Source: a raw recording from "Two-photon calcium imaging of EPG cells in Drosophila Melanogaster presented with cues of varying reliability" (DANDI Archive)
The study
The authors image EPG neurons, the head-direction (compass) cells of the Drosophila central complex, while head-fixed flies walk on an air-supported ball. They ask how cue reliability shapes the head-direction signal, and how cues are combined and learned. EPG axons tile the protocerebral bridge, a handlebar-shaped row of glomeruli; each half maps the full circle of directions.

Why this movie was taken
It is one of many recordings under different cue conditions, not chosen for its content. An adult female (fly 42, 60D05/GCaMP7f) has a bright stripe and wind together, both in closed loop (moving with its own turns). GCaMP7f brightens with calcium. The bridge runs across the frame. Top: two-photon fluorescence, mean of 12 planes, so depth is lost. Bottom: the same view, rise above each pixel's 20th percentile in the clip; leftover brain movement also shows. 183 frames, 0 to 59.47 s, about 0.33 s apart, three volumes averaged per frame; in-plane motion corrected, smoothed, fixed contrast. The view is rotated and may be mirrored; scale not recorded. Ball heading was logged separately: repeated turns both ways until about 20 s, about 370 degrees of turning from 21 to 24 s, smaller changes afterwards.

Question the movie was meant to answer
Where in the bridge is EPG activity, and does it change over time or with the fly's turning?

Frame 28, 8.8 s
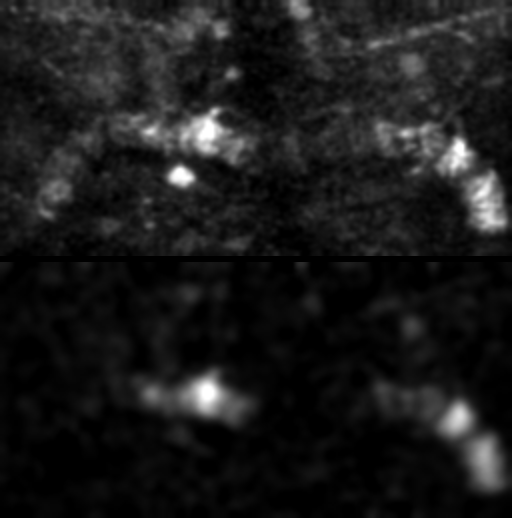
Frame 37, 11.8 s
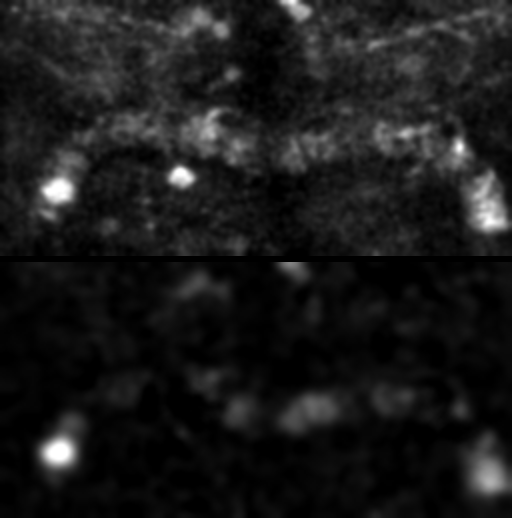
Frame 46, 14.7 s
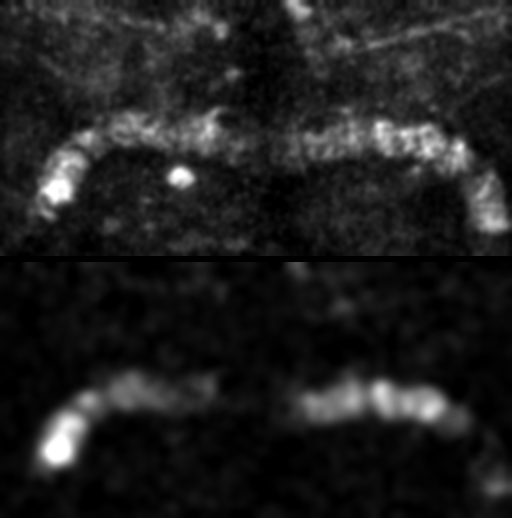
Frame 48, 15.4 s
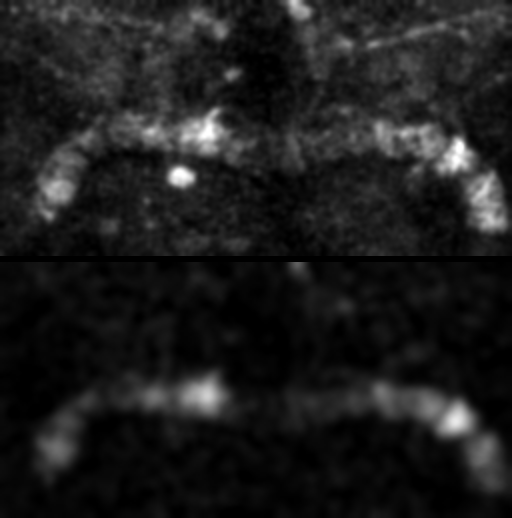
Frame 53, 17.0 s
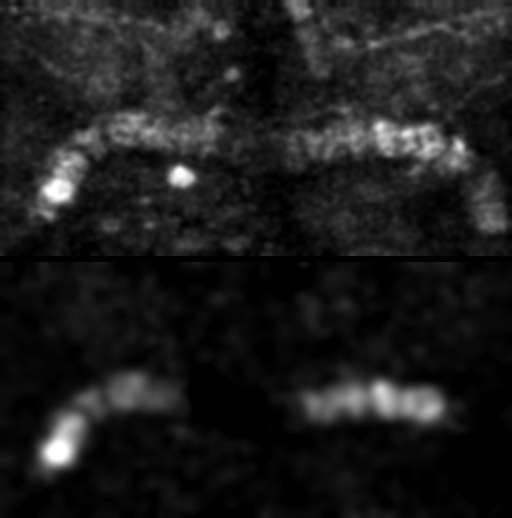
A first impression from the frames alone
Offset between bump and ball heading may shift by about one glomerulus or more, around 31 to 38 s. Seen: from 27 to 30 s the bump sits around the second glomerulus from the outer end of the half opposite the spot, at logged heading 417-418 degrees (57-58 modulo 360). Near 10 s it held a similar place at about 66 degrees. From 37.3 to 38.9 s it straddles the seam although heading is 407-415 degrees (47-55), whereas near 12 s straddling went with about -11 degrees. At 57.5 s it occupies the outermost glomerulus near 445 degrees, while at 45.4 s heading near 446 went with the second glomerulus. The change follows a backward step at 31-33 s that was larger than the logged turn (about 140 against 37 degrees). Inference: the cue-to-compass mapping may have slipped or been relearned, which is the topic of the study. The earlier notes treat mismatches as single events and do not consider a lasting shift.

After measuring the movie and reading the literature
Fly's compass sits off its earlier heading match
In one fly's one-minute clip the compass signal sat about 50 degrees away, after about 34 seconds, from where it had been earlier at similar headings, but the signal also wandered before and after, so the clip cannot tell a lasting shift from loose tracking.

A fly's compass cells carry one patch of activity per half-bridge, which should move one degree for each degree turned. The first reader saw the patch in different glomeruli late in the clip than earlier at similar headings, and proposed that the map slipped or was relearned near 31-33 s.

The tests that would decide this cannot be run here: the full trial, the stripe and wind positions, full-rate heading, and this fly's single-cue offsets were not available.

The difference itself is real in this one clip. At headings of 45-95 degrees the offset averaged -37 degrees before 31 s and +17 after 33.5 s, about one glomerulus. It stays at 38-55 degrees under every amplitude cut and heading window tried, and at 47-54 when the log is lagged by up to a second. Each half-bridge shows it. One of three matched pairs of still periods differs by more than 45 degrees.

The picture of one stable offset replaced by another is not supported. Offset was loose before 31 s (vector strength 0.52), and a brief early visit to matched heading read +64. Afterwards it moved through -16, +26, +64, +9, +129 and +18 degrees. Most of the backward step reversed within two seconds, and similar over-responses came earlier. Over all headings the difference is 21 degrees, within a circular-shift control. The best change time is anywhere from 33 to 39 s.

The other movies give a mixed answer. Unmatched 8-s offset steps exceed 45 degrees in four of four, but exceed this clip's in one. At matched still headings three of three change by 21 degrees or less, against up to 59 here. That weakens the ordinary-drift reading, and I lowered it.

Could the rendering produce it? Averaging 12 planes hides depth movement, and two structures at the frame edge brightened lastingly near 31-33 s. In-plane shift was under 0.4 px, and simulated gain tilts move the phase by under 10 degrees, so this is unlikely to be the sole cause. The excerpt was picked for turning and may overstate instability.

The paper uses offset spread as its accuracy measure and never shifted the cues in this protocol. The nearest known result mentions slow drift of cue preference in control flies. I infer loose anchoring and over-response without lasting change at 55%, a lasting shift at 28%. Cause and synaptic mechanism are untested.

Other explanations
(1) Lasting shift of the cue-to-compass map (relearning or attractor slip), about 28%. For: matched-heading evidence above; the clip is about 55-115 s into the 800 s paired block (volumes 503-1051 at 9.18 Hz), when the paper says learning occurs. Against: loose offset before, the +64 early visit, no sharp time, later excursions to +64 and +129. 

(2) Undersampled or inaccurate heading (1.5 s log, FicTrac error, wind nozzle lag), about 10%. For: the 32.7 s bump peak lies between log points. Against: lags up to 1 s leave 47-54 deg; still plateaus differ. An accumulated tracking error is not excluded by logged heading, but the cues are driven by the same FicTrac signal. 

(3) Brain movement, focus change or the display processing as sole cause, about 5%. The clip is a mean of 12 planes and 3 volumes, so depth is lost, and z movement is not corrected in this rendering. For: two structures at the top edge brightened lastingly from about 31-33 s at the same bump phase (147 to 188, 186 to 239 units), and a bright spot near the bridge rose about 9% at 32-42 s; their identity is unknown. Against: in-plane shift under 0.4 px; a 50% left-right gain tilt moves phase 4-7 deg and a 100% tilt 6-10 deg; separate baselines keep the shift; both halves show it. Non-linear depth effects were not simulated. The 60 s excerpt was chosen for the most turning of three, so it may favour large offset changes. 

(4) The cues were moved relative to the ball, about 2%: the paired protocol had no shifts, but cue logs were not available.

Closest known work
PMC9729112 (opened, passages around offset and drift): nearest. States that EPG cue preference shows slow representational drift over long intervals even in controls, distinct from abrupt changes after ExR2 or dopamine manipulation. Same: preference to a cue moves unprompted. Differs: minutes rather than seconds, other recordings. 
PMC12321575 (source, opened): same preparation and offset measure; differs in comparing blocks. 
PMC12724720 (preprint, opened, passages): offset consistent with a cue, highly variable in darkness, a small subset of flies remap between sessions; differs in timescale. 
PMC10060160 (abstract only, not opened): mouse head-direction drift without cues. 
Left as new: at most one example, in one fly, of a shift of about one glomerulus within seconds with two unshifted cues.

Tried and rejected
Opposite heading sign: vector strength 0.38 against 0.66. Halves separately, dF/F, lower panel: same sign of shift. Gain tilt and separate baselines: too small to explain it. All-heading change-point scan: largest split 27 deg at 17 s, not 31 s. Circular-shift control: not significant. Heading map plus step: helps, time poorly defined. My earlier claim that wander is as large or larger in the other movies: dropped after the plateau and heading-matched tests. Wind-only movie: mostly motionless, not tracked. First residual-motion script failed, rerun. Literature searches returned no earlier fly remapping paper closer than those named.

